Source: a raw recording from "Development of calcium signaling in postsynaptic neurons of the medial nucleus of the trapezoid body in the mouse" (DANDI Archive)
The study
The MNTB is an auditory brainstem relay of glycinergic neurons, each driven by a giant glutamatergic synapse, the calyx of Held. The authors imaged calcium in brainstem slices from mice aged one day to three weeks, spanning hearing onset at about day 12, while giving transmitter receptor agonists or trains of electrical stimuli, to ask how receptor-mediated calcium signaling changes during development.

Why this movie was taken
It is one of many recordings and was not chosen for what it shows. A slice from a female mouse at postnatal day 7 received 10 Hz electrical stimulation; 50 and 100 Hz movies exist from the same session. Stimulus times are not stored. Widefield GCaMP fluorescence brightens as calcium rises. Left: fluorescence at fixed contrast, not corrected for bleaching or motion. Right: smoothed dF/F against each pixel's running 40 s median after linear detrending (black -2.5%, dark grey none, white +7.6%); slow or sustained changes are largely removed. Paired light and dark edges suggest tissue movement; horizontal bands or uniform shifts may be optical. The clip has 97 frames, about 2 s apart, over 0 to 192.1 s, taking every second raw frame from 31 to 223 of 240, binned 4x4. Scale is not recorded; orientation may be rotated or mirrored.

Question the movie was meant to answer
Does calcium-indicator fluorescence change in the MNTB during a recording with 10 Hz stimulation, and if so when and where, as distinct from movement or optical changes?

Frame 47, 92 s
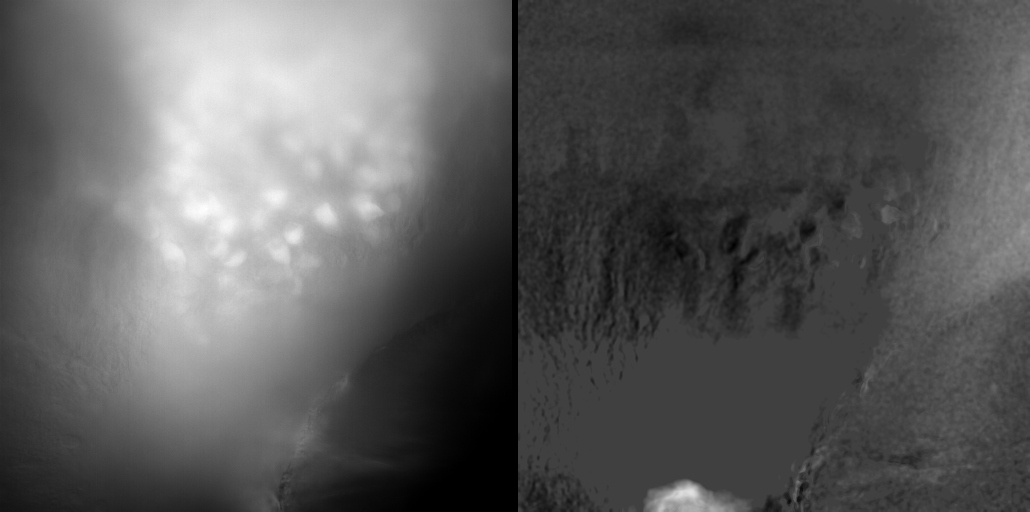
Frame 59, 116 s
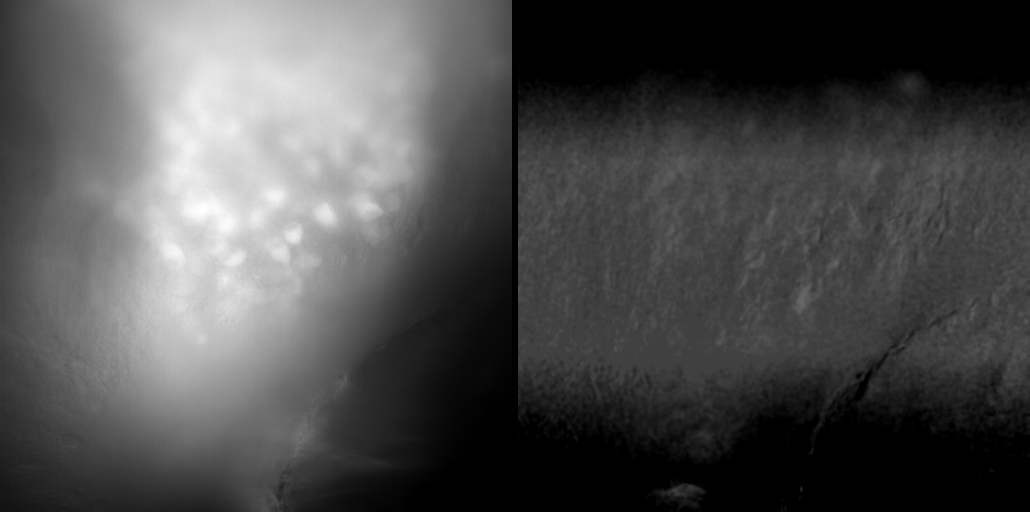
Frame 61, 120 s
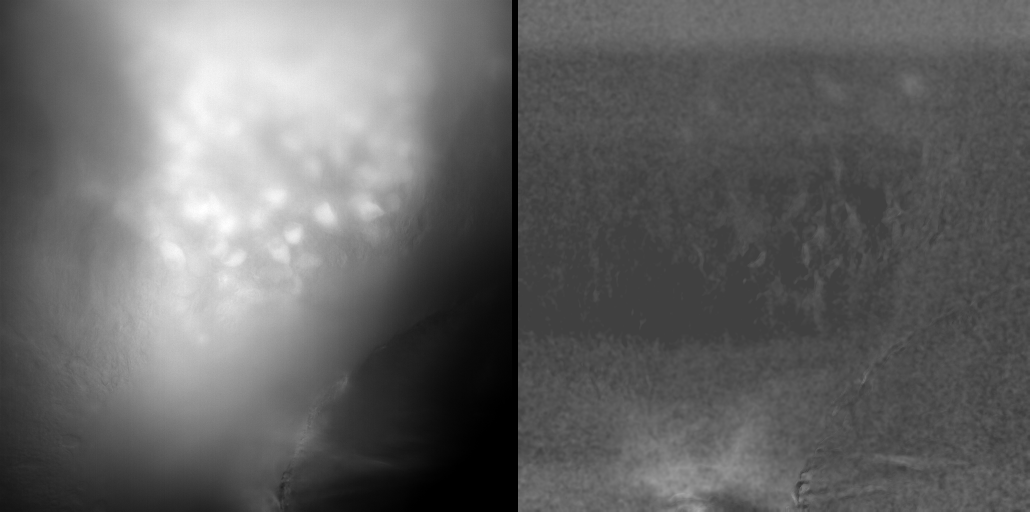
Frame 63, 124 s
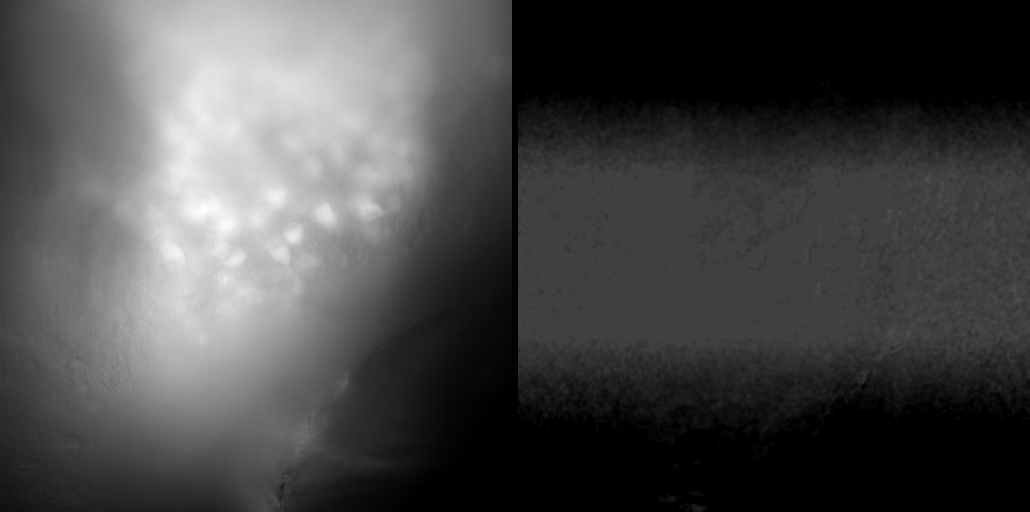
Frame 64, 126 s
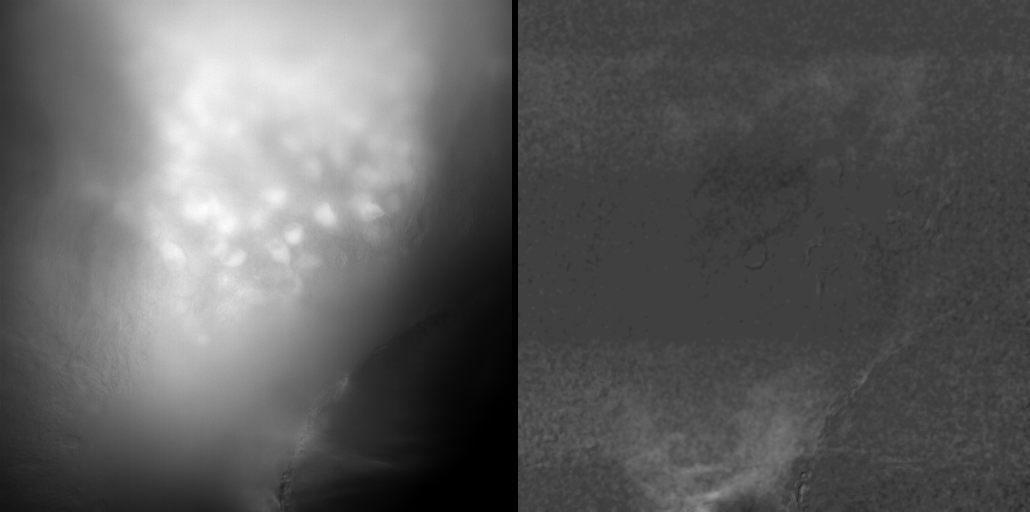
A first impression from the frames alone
Very large local signal with decay lasting over a minute, outside the focused neurons. Seen: a round zone that resolves into no cells rises about 25% by 96 s, far more than any neuron. It is 17% up at 112 s, 13% at 120 s, and still about 6% up after 140 s. Known: action-potential calcium in axons clears much faster, whereas glial calcium, store release or depolarization block can last tens of seconds. Inference: sustained fibre or glial calcium, perhaps near a stimulating electrode. Rivals are scattered light, local autofluorescence change or a displaced object.

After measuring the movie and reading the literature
Slow local glow when stimulation was probably given
In one recording of a mouse brainstem slice, a blurred patch near the slice edge brightened once by about a third, at the likely time of electrical stimulation, and faded over about half a minute; the cause is untested, but calcium-reporting inhibitory cells or fibres close to the stimulating electrode are the likeliest source.

What cannot be tested comes first. This is one event in one movie, with no stimulus log, visible electrode, calcium-insensitive wavelength or drug control. The same row-referenced measurement that flags 42 of 793 blocks here finds no comparable zone in 0 of 4 other stimulation movies. Cause and cell type are therefore inference.

The event itself is solid. A blurred patch near the slice edge is flat until 90 s, rises over three frames to 34% at 96 s (26% against tissue in the same rows), and fades with a time constant near 27 s onto a weak plateau. Pseudo-onsets in this movie give no hits. Motion would give about 1%, and focus, saturation and banding do not explain it. A band at the right edge rises too but clears by 98 s, so neither sampling nor indicator imposes the slow decay. The patch seems to move towards the nucleus, but core and flank pixels peak together: a compact decaying spot over a broader plateau, which may include drift.

None of the focused somata (0 of 21) approaches the patch. Their median raw rise is 2.6%, close to the authors' 2.7%, but only 1 of 21 exceeds its immediate surround and 5 of 21 fall below it. Most of what looks like a cell response is diffuse light. I therefore do not use the match with the paper, or the fall with distance, as support.

The onset, raw frame about 122, agrees with responses in the four other stimulation movies at about 120-129. The authors placed a 127 um-core electrode at the ventral midline, and the patch lies by the tissue edge at the field border. A small spot beside it darkens for a few seconds at about the end of the train, which fits either an electrode effect or an optical one. Directly driven, out-of-focus glycinergic cells or processes near the electrode are my best explanation, at about 55%.

The reader's interpretation is partly supported: a sustained signal timed to probable stimulation fits, and electrode proximity is plausible. The fibre and glial parts are not supported. GCaMP6f is under GlyT2-Cre, so calyceal axons and most glia should be dark, though glycinergic fibres remain possible.

The passages read in the source do not report the zone. Prolonged calcium around a stimulating electrode is known from cortex, and signals strongest beside the electrode from slices. What remains is mainly a caution: diffuse glow can pass for cell responses in whole-soma measurements. TTX, a control wavelength, moving the electrode and the missing 50 and 100 Hz movies would decide it.

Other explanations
1. Reversible electroporation or depolarisation block near the electrode. A sub-case of the best explanation, about 25 of its 55 points. FOR: slow decay, residual plateau, neighbouring dark spot. AGAINST: mostly recovers. Not separable here.
2. Glycinergic cells or terminals outside the focused cluster (for example ventral nucleus of the trapezoid body) with intrinsically prolonged calcium, wherever the electrode was. FOR: reporter line, broad plateau. AGAINST: focal peak at the field border, no repeat. About 17%.
3. Non-calcium optical change: electrode or bubble movement, tissue swelling, autofluorescence. FOR: the brief dark spot; a lasting 5-9% darkening at a corner of rec_16244183 after its train; no control wavelength. AGAINST: large peak, smooth shape, no moving object seen in the raw crops, lateral motion predicts about 1%. About 17%.
4. Glial calcium. FOR: time course. AGAINST: GlyT2-Cre reporter, unless Cre is ectopic; core and flanks peak together at 2 s sampling. About 6%.
5. Calyceal or trapezoid-fibre calcium. AGAINST: these excitatory axons should not carry the indicator. Glycinergic fibres belong to the best explanation. About 3%.
Other or unknown: about 2%.

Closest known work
Nearest: PMC11002944 (passages opened). Same: calcium rise around the electrode with 10 Hz stimulation, prolonged at the centre, durations that outlast the train. Differs: in vivo adult mouse cortex, Thy1-GCaMP6s, 20 uA, and in its representative case a fall below baseline about 5 s after offset. Left as new: only the setting (P7 brainstem slice, GlyT2-driven GCaMP6f) and a tau near 27 s, seen once.
PMC11727817 (passages opened): hippocampal slice, Fluo-4. Same: largest signal at the stimulating electrode, falling by about 100 um, TTX-sensitive. Differs: 1-3% and fast.
PMC8552016 (passages opened): GCaMP response modelled as decaying with distance from the electrode in cortex; the passages show no slow residue.
PMC8485730 (passages opened): background fluorescence change during deep brain stimulation; differs in preparation.
PMC12947303 (passages opened): 10 Hz microstimulation and microglia; not close.
PMC4114201 (not opened, abstract only): VNTB inhibitory projections to MNTB.
PMC13679670 (passages opened): source paper, same preparation, zone not reported in them.

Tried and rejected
Travelling wave: core and flanks peak together; compact decaying part plus broad plateau. Tissue motion: predicts about 1%. Focus change: cell sharpness stable. Banding: excluded frames, and the event survives row referencing. Saturation and global light change. Slow indicator or sampling: right band clears by 98 s. Dropped on recheck: the rec_16244221 corner as a repeat, and the somatic median as evidence of normal synaptic responses. An electrode shadow could not be identified in the raw crops.
Could processing have made it? The right panel's running median distorts slow decays, so I used the left panel, which has no baseline correction. Binning 4x4, 8-bit storage with gamma, and skipping every second frame cannot create a 40 SD local rise, but they limit timing to about 2 s and may hide fine structure. Widefield imaging sums over depth, so "resolves into no cells" does not show that no cells are there.

